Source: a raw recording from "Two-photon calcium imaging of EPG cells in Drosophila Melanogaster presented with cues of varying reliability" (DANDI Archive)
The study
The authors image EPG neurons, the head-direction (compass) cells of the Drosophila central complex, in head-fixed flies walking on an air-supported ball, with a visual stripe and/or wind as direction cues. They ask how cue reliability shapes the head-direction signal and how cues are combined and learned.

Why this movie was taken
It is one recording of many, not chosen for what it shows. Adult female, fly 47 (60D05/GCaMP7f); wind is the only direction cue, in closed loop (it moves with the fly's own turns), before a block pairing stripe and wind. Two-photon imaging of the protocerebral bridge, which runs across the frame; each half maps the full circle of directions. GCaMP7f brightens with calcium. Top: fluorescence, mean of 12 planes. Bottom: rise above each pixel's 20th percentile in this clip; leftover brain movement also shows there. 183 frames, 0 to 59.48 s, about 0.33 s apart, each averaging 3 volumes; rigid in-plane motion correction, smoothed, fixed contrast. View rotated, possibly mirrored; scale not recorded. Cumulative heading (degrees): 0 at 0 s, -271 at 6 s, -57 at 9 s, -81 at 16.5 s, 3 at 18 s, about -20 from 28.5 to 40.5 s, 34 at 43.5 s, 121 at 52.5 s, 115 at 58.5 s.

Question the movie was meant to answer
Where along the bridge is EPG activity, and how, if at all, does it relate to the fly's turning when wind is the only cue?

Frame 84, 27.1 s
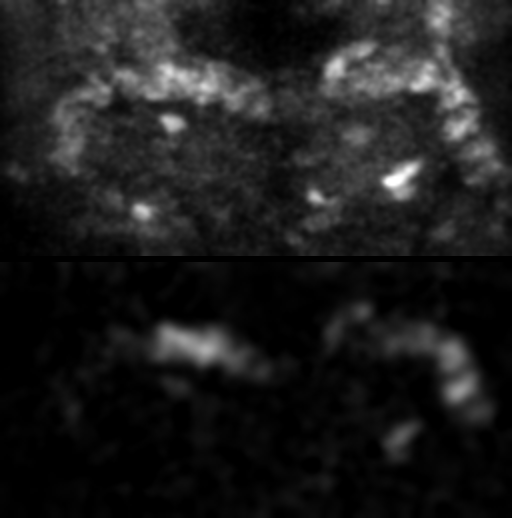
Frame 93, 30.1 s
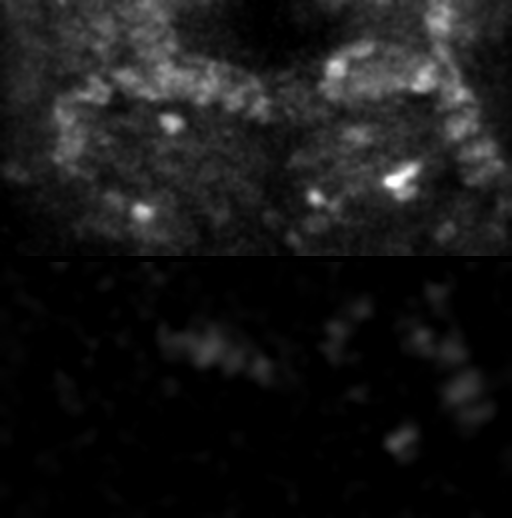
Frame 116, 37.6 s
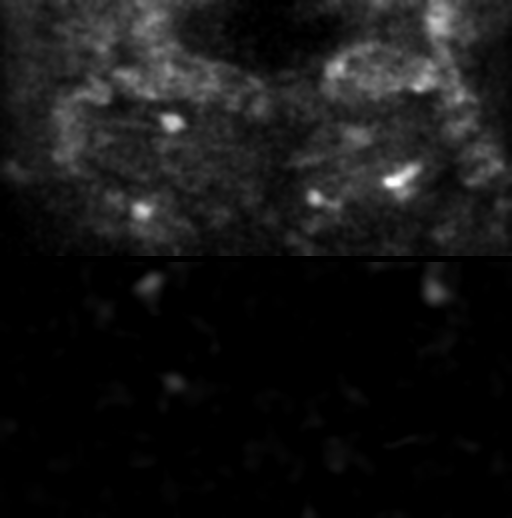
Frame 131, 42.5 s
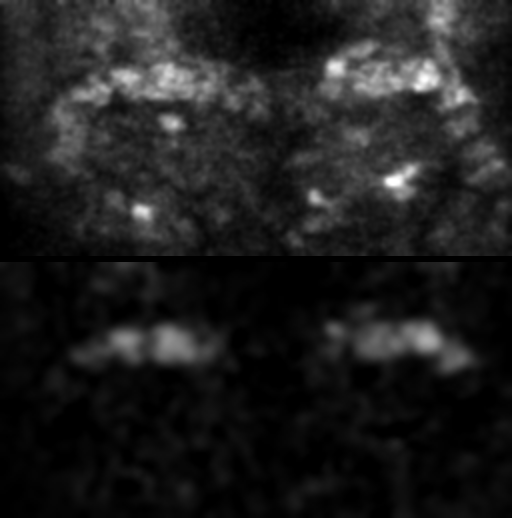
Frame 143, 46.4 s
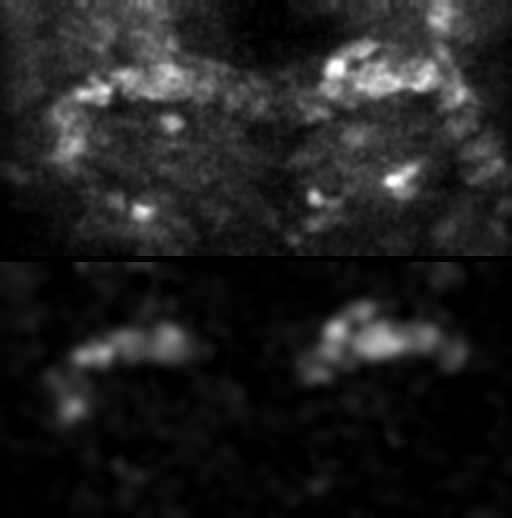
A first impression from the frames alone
The bump sinks almost to baseline during steady heading, then returns displaced. Seen: matched activity fades after 28.8 s and no pair is readable near 37.6 s. Faint activity at 40.5 s is already about one glomerulus in the positive-turn direction from the last readable peaks, with heading still near -22 degrees. Established: persistent EPG activity is usually thought to hold heading, and its amplitude falls in quiet flies. Inference: heading may survive as weak or non-EPG activity that drifts, or be rebuilt from wind on waking. Wind alone evidently did not keep a strong bump. The percentile baseline could hide a weak remnant.

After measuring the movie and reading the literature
Fly's compass signal fades at rest, returns shifted
In one event in one fly, the compass signal faded almost to nothing while the fly was not turning and came back about 40 degrees away, a shift no larger than this signal often shows while the same fly is active.

The test that limits this finding comes first. The shift across the silent gap is about 40 degrees, but outside the gap the same bump changes its offset from heading by 40 degrees or more in 54% of 56 overlapping comparisons at the same lag. The move is real and unremarkable. The test that would reveal a cause, moving or removing the wind during the silence across many collapses, cannot be run here.

What is seen is one event in one fly. Raw fluorescence in both bridge halves falls from about 265 to 185 units and recovers. Nearby tissue, a static spot and image position hardly change. Recorded heading changes by 2-3 degrees, while the bump returns about 40 degrees further in the positive-turn direction in both halves; percentile baselines give 23 to 49. Averaging twelve planes and three volumes can dilute a weak bump and hide fast movement, and the phase axis is uncalibrated arc length. It would not by itself make a collapse with recovery or shift both halves alike. Axial motion was not corrected in the movie but is not suggested by the steady landmarks. The clip was chosen for turning, so it says nothing about frequency.

Whether the bump moved during stillness is open. A percentile-baseline decode places it at the new phase by 33.5-35 s in both halves, and above-floor peaks agree. However, that signal barely passes its noise null, the right half does not exceed an off-bridge control, and the halves disagree at 35-36.5 s. Left-right covariance in the gap is near its shuffled value.

Other recordings narrow the claim. The bump is weaker at rest in 5 of 5 recordings with still stretches, including this one, from 4 flies. It nearly disappears in 2 of 5. Of those two collapses one returns displaced; the other, fly 36, returns within about 15 degrees after about 47 s. In the remaining three a weaker bump stays in place. One of these had a stripe as well as wind, so the weakening is not specific to wind alone.

The nearest paper opened, PMC9729112, already reports that EPG bump amplitude follows rotational speed, and drift is described in others. The source paper states that the bump is stable when the fly is not moving and leaves immobile or poorly fitted points out of key analyses. What remains is a single example of phase measured on both sides of a collapse with wind on. Lower gain at rest plus ordinary wander is the best account; the cause of the lower gain is inferred.

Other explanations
1. Pre-collapse position was the outlier. Offset was 170 at 20-25.5 s, 120 at 26.5-29.2 s, 161 at 40-41 s and 150 at 42.5-47 s, and ranged from 129 to 196 in the other active windows. The move may undo the drop just before the fade. About 50% as a description; compatible with the main explanation.

2. Rebuilt from wind at waking, without memory. Against, weakly: the displaced trace at 33.5-35 s. For: late in the gap no bump is securely readable, and the restart offset lies near earlier ones. About 25%; cannot be tested without moving or removing the wind.

3. Restart is the start of the coming turn (heading -22 at 40.5 s, -2 at 42 s). Against: frames 124-125 are already at +38/+39. Heading is sampled only every 1.5 s. About 10% as the whole account.

4. Baseline or history artefact of phase. The sign holds under four baselines but the size varies from 23 to 49 degrees with percentile baselines. About 10% for the displacement being wholly artefact.

5. Wind too weak a cue. Not supported: fly 45 with stripe plus wind also dropped (about 0.53 to 0.17-0.25), and flies 47 and 45 with wind alone after pairing kept a weaker bump at rest. Different blocks and flies, so not a controlled test.

6. Axial motion. Only in-plane motion was corrected; steady tissue and spots argue against it, and it does not predict recovery with movement. Under 5%.

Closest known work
NEAREST: PMC9729112 (opened): EPG bump amplitude correlates with rotational speed, partly through ExR2 dopamine, citing earlier reports. Same: weaker bump with less turning. Left as new: only that the phase before and after one near-complete collapse was measured with wind as the cue.

PMC5440168 (opened): E-PG amplitude varies with angular velocity and the bump drifts in darkness. Differs: no rest collapse with wind in the passages read.

PMC5306390 (opened): model with about 1 glomerulus/s spontaneous drift, stated comparable to in vivo. Differs: model, no amplitude collapse.

PMC9286743 (opened): ring attractor model with diffusion; says the fly bump stays put only for several seconds, citing Kim et al. 2017.

PMC8297946 (opened): sleep and head-direction model in which R5 activity lowers bump amplitude. Sleep was not measured here.

PMC10881393 (opened): several analyses leave out standing-still time points.

PMC12724720 (opened): octopamine and offset plasticity; no matching passage.

Seelig and Jayaraman 2015 (PMC4704792): not available; remembered as describing bump persistence in standing flies, an unverified lead.

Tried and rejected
Motion, focus and bleaching as cause of the collapse: rejected.

Percentile-display artefact: rejected for the collapse; raw fluorescence falls.

Displacement larger than ordinary wander: rejected (54% of 56 comparisons reach 40 degrees).

Continuous drift through the gap: not established; slopes are 0.5-3.8 degrees/s by side and percentile baseline, and of opposite sign with the floor baseline.

Live bump late in the gap: not established; covariance near null, halves disagree at 35-36.5 s.

Gap-floor vector phase as a decoder: rejected; it gives 27/54 at 30.2-32 s, away from the pre-gap phase.

Collapse specific to wind alone: not supported.

Displaced return as a rule: fly 36 lost its bump for about 47 s and returned at L 199, R 217, against L 213, R 227 when last readable.

Fly 33: no quiet period, poor mask, not used.

